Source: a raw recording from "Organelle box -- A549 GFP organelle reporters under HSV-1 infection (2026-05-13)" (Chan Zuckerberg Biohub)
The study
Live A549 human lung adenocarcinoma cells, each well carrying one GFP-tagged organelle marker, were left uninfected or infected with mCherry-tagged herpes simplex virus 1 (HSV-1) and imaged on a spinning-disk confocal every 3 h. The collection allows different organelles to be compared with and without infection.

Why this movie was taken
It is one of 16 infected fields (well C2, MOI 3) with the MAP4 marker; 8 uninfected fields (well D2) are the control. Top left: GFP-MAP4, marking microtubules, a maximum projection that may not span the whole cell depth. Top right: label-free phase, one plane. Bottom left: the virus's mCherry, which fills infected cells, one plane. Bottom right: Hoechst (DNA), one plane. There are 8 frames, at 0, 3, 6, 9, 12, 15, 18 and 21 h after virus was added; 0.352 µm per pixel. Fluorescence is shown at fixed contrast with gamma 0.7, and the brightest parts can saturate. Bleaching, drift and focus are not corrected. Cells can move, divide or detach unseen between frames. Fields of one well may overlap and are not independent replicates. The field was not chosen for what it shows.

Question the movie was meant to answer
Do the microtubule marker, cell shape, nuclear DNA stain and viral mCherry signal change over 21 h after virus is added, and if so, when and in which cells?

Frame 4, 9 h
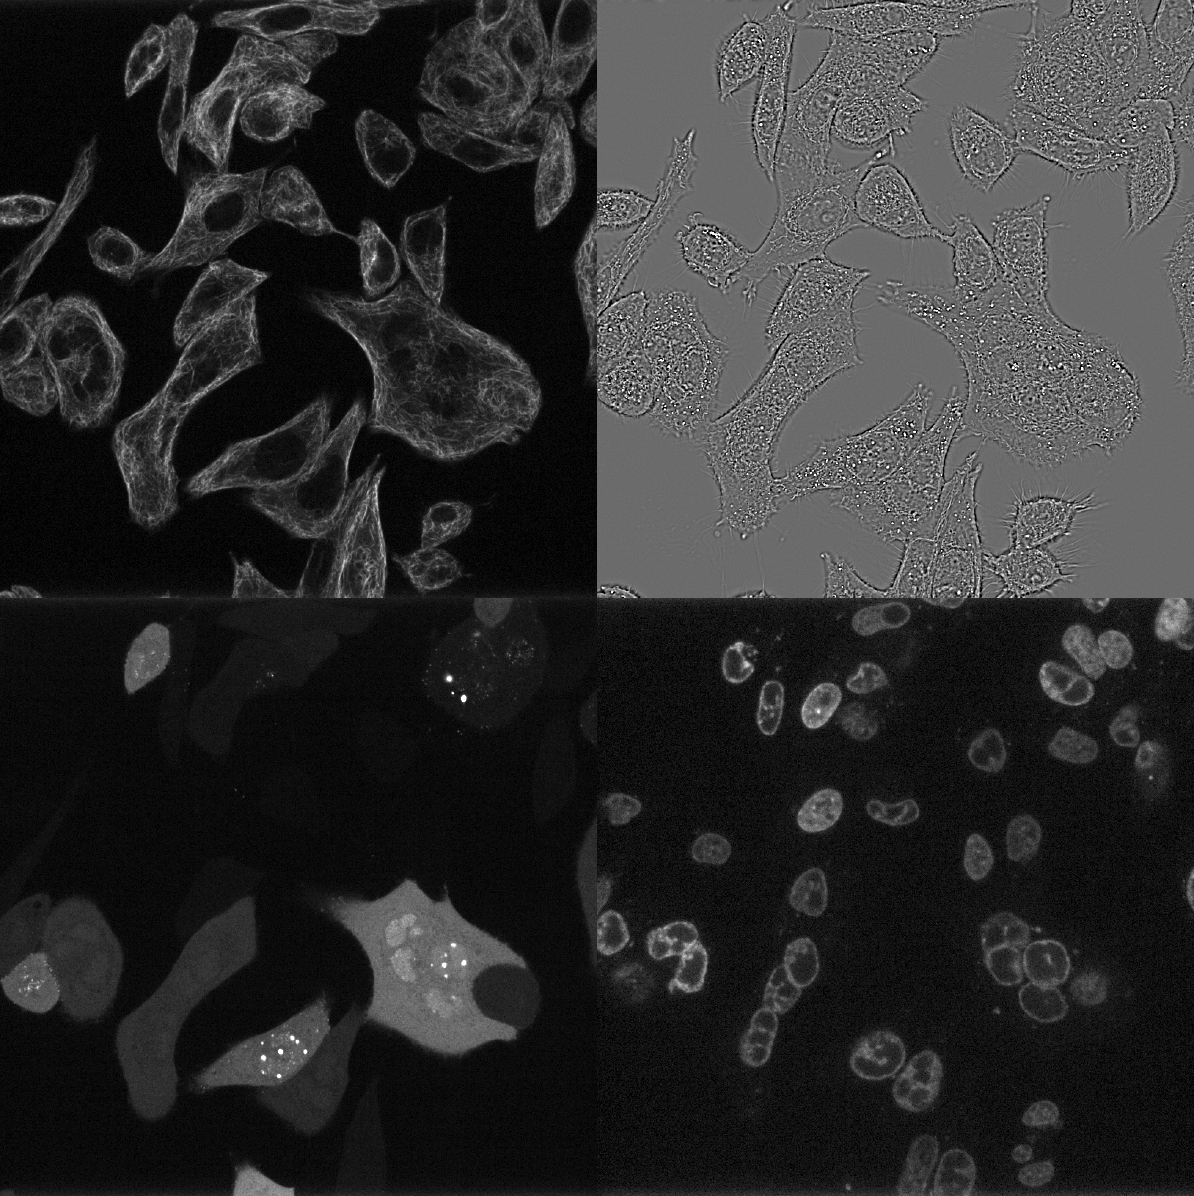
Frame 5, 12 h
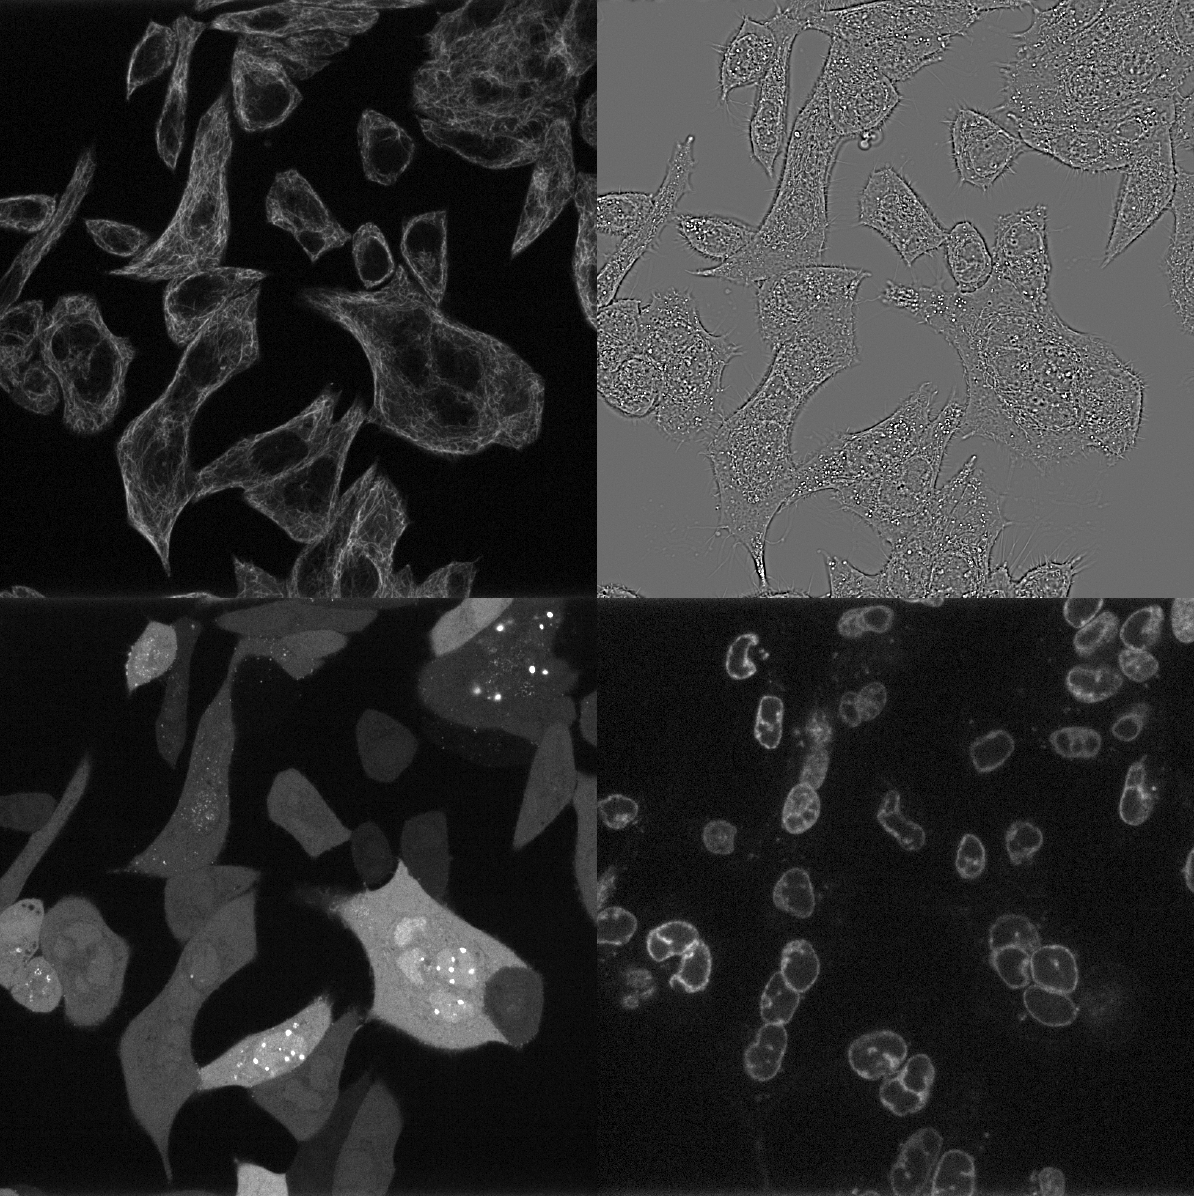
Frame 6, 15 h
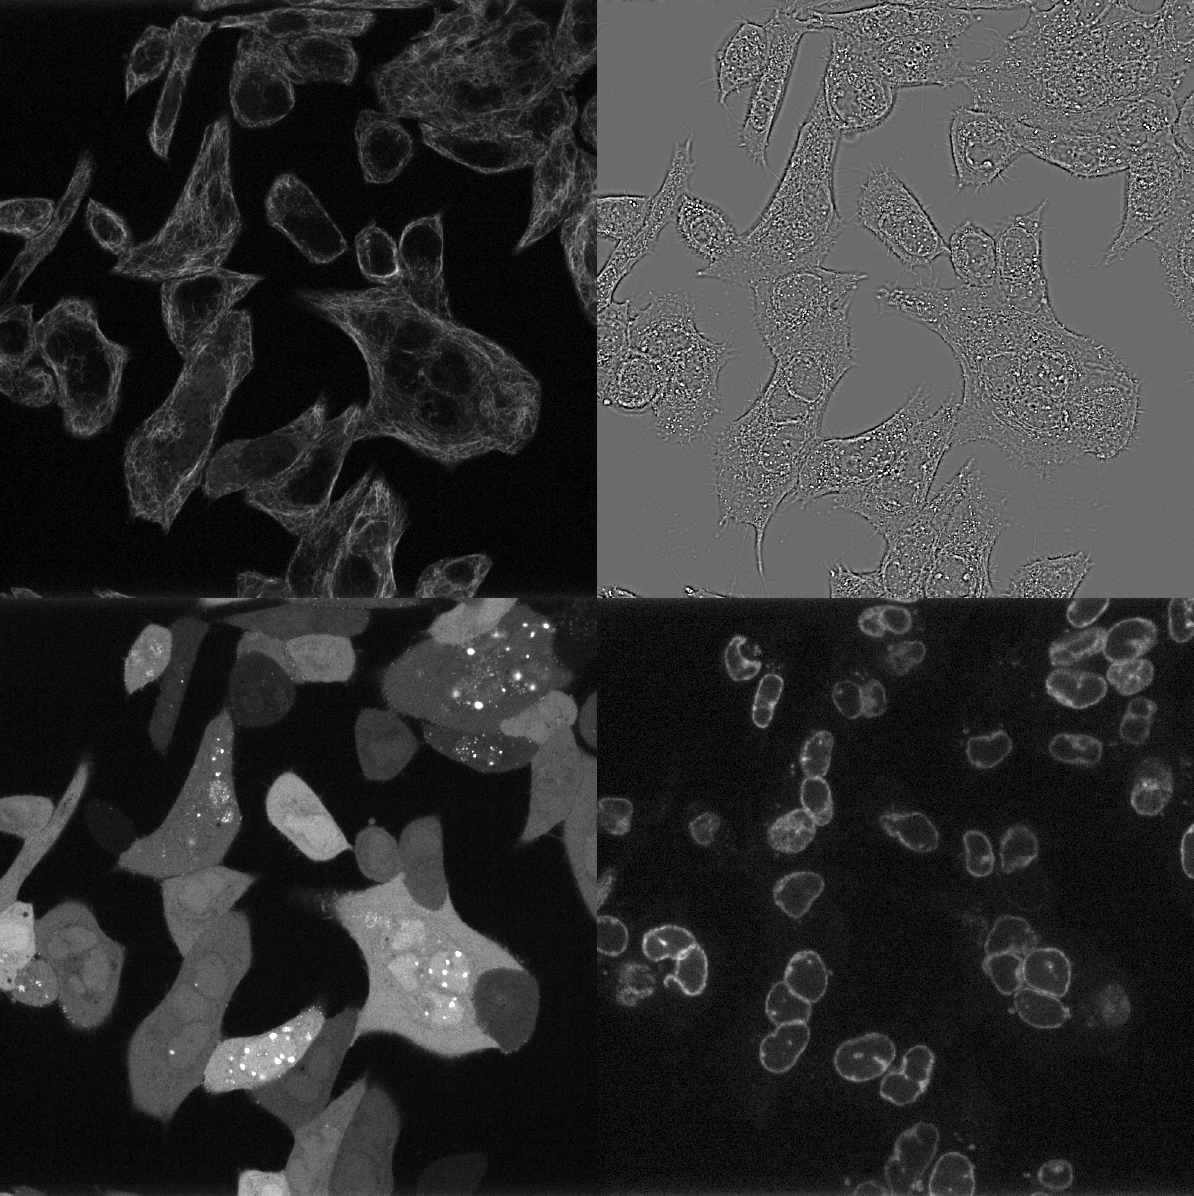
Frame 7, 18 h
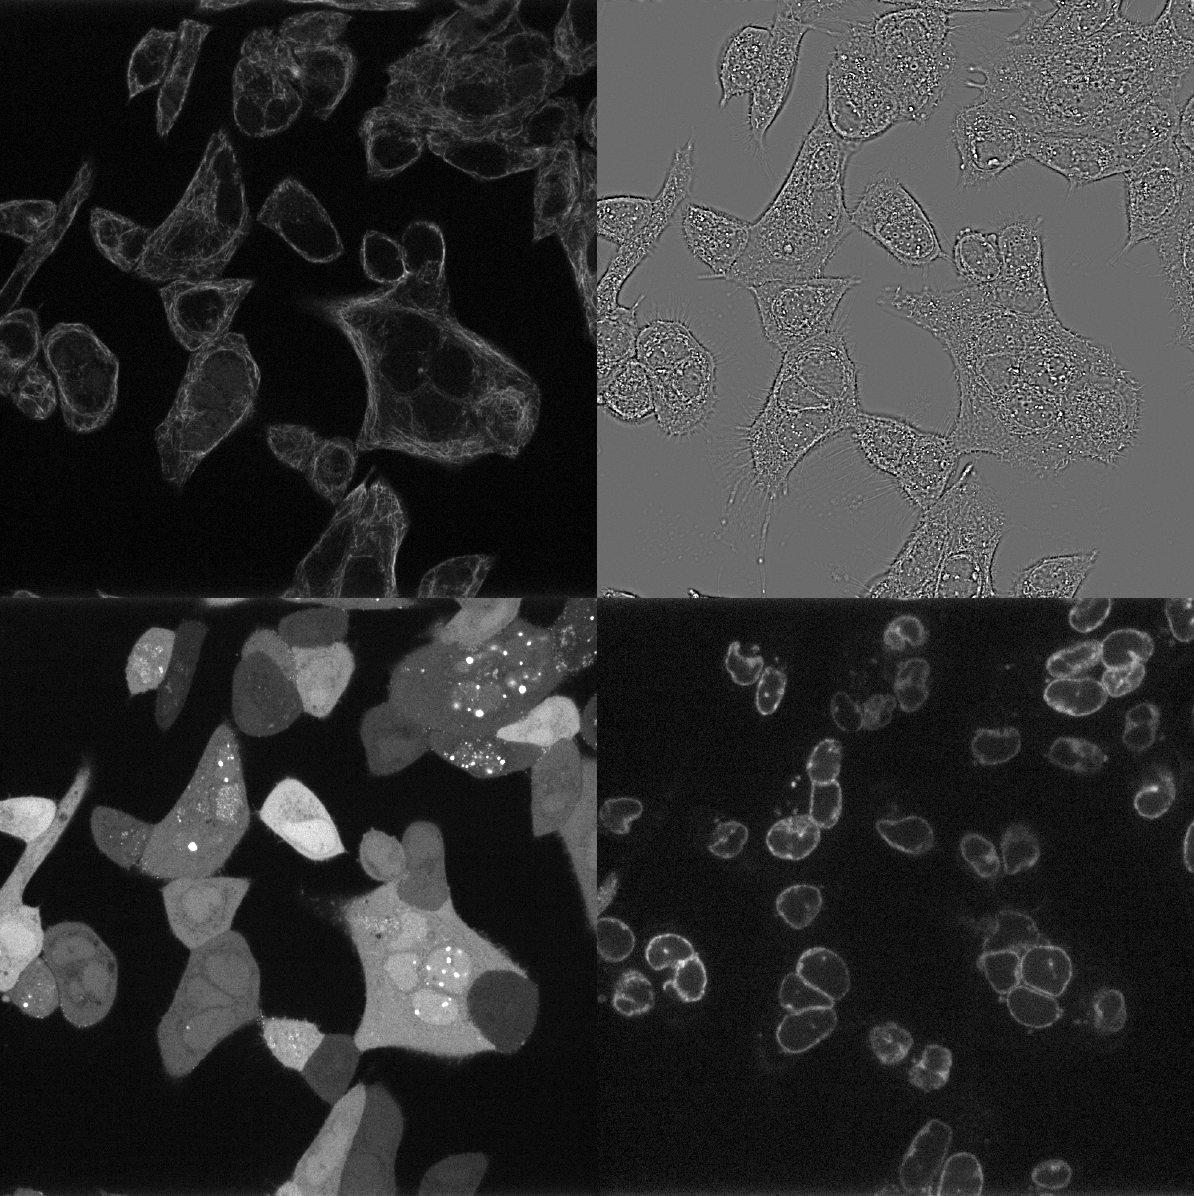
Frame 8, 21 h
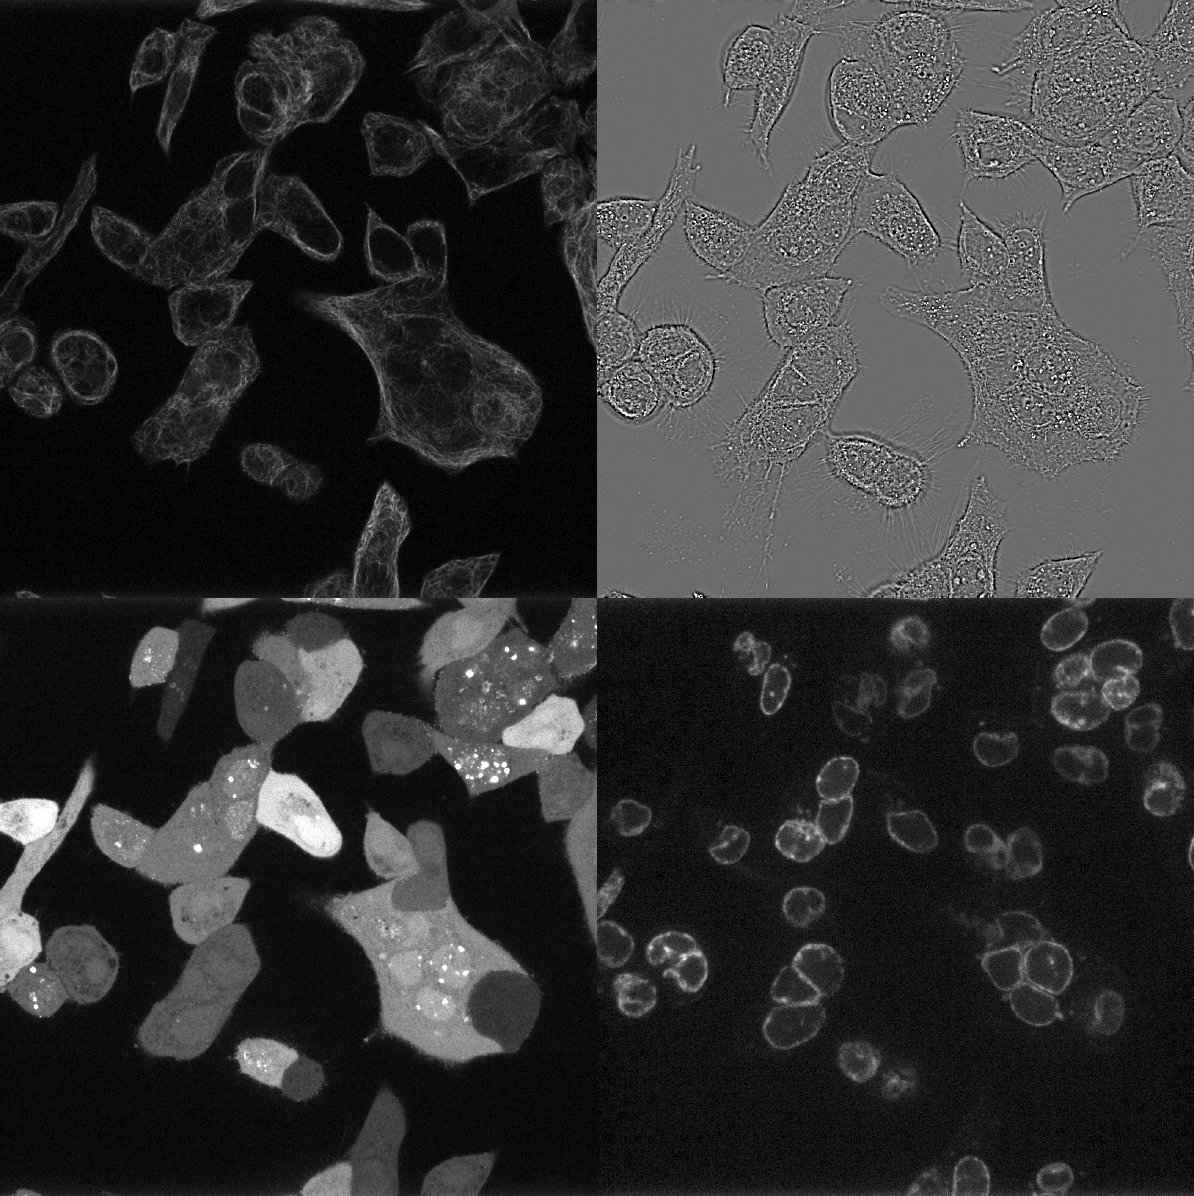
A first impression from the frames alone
Nuclei sharing one cytoplasm hold different viral patterns for hours. In the first syncytium, from 9 h onward, some nuclei contain smooth lobed mCherry areas while others hold discrete very bright foci, and the difference is still visible at 21 h. In the upper-right syncytium at 9 h, one hollow nucleus has large foci while two nuclei keep dense chromatin; foci multiply in the shared territory later. Mobile cytoplasmic viral proteins should equalise between nuclei of one cell, so something local to each nucleus probably sets the pattern: number of viral genomes, time of genome arrival, or nucleation of an assembly or aggregate. This makes a natural test of nuclear autonomy in infection.

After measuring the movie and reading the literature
Fused nuclei share viral protein, not bright spots
In one herpes-infected fused cell the glowing viral protein spread evenly among four nuclei, yet in the single plane imaged most of the bright viral spots stayed for 12 hours in the nucleus that seems to have been infected first.

When HSV-1 fuses cells, several nuclei come to share one pool of cytoplasmic protein. The first reader saw such nuclei keep different viral mCherry patterns for hours. This holds clearly in one syncytium, in one imaged plane. Tests that would show the cause (full z-stacks, genome or capsid labels, founder tracing in more syncytia) could not be run or were not done.

In the first syncytium the four nuclei have nearly equal soluble mCherry and equal surrounding cytoplasm, while an unfused neighbour stays sharply darker. Strong foci are unequal: 0, 0, 5, 0 at 9 h and 0, 1, 7, 2 at 21 h. The rich nucleus keeps the same constellation of foci over hours, and two poor nuclei are as well focused. Several things weaken this. The rich nucleus has the largest section, it was chosen because it was rich, the test across all four nuclei gives p 0.01 to 0.11, and with a lower threshold the 9 h counts are 2, 4, 6, 3.

'Smooth lobes' against 'foci' is not a true alternative: the rich nucleus also has the smooth signal, lobes elsewhere spread out, and two of three lobed nuclei gain foci. In the second syncytium one hollow nucleus leads at 9 h, but all four have strong foci at 12 h, numbers fit nuclear area at 18 h, and the early leader has no strong focus at 21 h.

At 3 h only one cell of the first group is mCherry-positive. By shape and position its nucleus becomes the rich one. I infer that foci are poorly exchanging assemblies retained where they form and that the founder had a head start; delay alone is not enough, since the later nuclei never catch up.

Across 50 nuclei in 17 multinucleate cells picked by eye, soluble mCherry is almost entirely a cell property (intraclass correlation 0.97). Focus number also clusters by cell, less tightly (0.44-0.46). Only 2 of 17 cells are uneven beyond chance, uncorrected, both in the main movie, and one of these may not be a single cell. None of three other infected movies repeats it.

Nuclear aggregates of tagged capsid protein are known (PMC3432071). I found no comparison of nuclei within one HSV-1 syncytium in a short search. The record names neither a paper nor the tagged protein. The result is a lead from one cell, not a rule.

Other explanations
1. Single-plane sampling, nuclei at other heights hiding foci: about 25% as the full account. For: one plane, few foci, blurred foci in syncytium 2, R has the largest section, UL's rim is dim. Against: LM and Lo rims as sharp as R's; the same foci in the same places for hours. A plane can still be in focus and miss foci above or below it; not testable here.
2. Number or arrival time of viral genomes per nucleus: about 35%, overlapping with the main explanation; not testable here.
3. Chance nucleation, no founder effect: about 35%. For: 2 of 17 cells uneven without correction, R chosen post hoc, lead lost in syncytium 2. Against: 5 of 5 strong foci in R at 9 h.
4. Nuclei not in one cytoplasm: about 5% for syncytium 1 (uniform mCherry around four nuclei, sharp drop at the unfused neighbour). More open for the second uneven cell, M3 (4/0/1): a possible boundary shows at 21 h, and its '0' nucleus is full of fine specks below the strong threshold.
5. Foci set by the cell: true in part. Within-cell spread of counts is below shuffled (14.5 vs 26.6, p 0.0008); 7 of 17 cells have no strong focus in any nucleus.

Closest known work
Nearest opened: PMC3432071 (passages only). Tagged HSV-1 capsid protein VP26 forms nuclear aggregates, often without capsids, depending on tag, cell type and stage. Same: bright nuclear aggregates. Differs: the passages read do not compare nuclei in one fused cell; our tagged protein is unknown. Left as new: unequal focus number among nuclei with equal soluble protein, in one syncytium.
PMC7948757 (opened, passages only): live reporter stages of HSV-1; no per-nucleus comparison in the passages read.
Not opened, abstract openings only: PMC5138200 (limited genomes expressed per cell), PMC5671993 (onset differs by more than 3 h between cells), PMC4038623 (VZV syncytium formation), PMC6546242 (replication compartments review). None of these openings compares nuclei within one HSV-1 syncytium.

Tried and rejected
Auto-segmentation merged touching nuclei; seeded watershed on the Hoechst rim was used instead. It under-segments dense nuclei of syncytium 2 at 9 and 12 h and some nuclei of other cells, so small areas are approximate. Stable alternative 'lobed' and 'focal' nuclear types were rejected (lobes spread; focal nuclei share the smooth signal). Full nuclear autonomy was rejected (foci cluster by cell). Projection and averaging: mCherry and Hoechst are single planes, so projection cannot create foci, but excerpting one plane could create or enlarge the difference in number; the GFP projection was used only as a guide to cell outlines. Images are reduced, gamma was undone only approximately, and saturation (40-120 pixels in the syncytium 1 box) clips brightness and could merge close foci. Bleaching and drift cannot create differences among nuclei in one frame. Cells in a check were picked by eye.

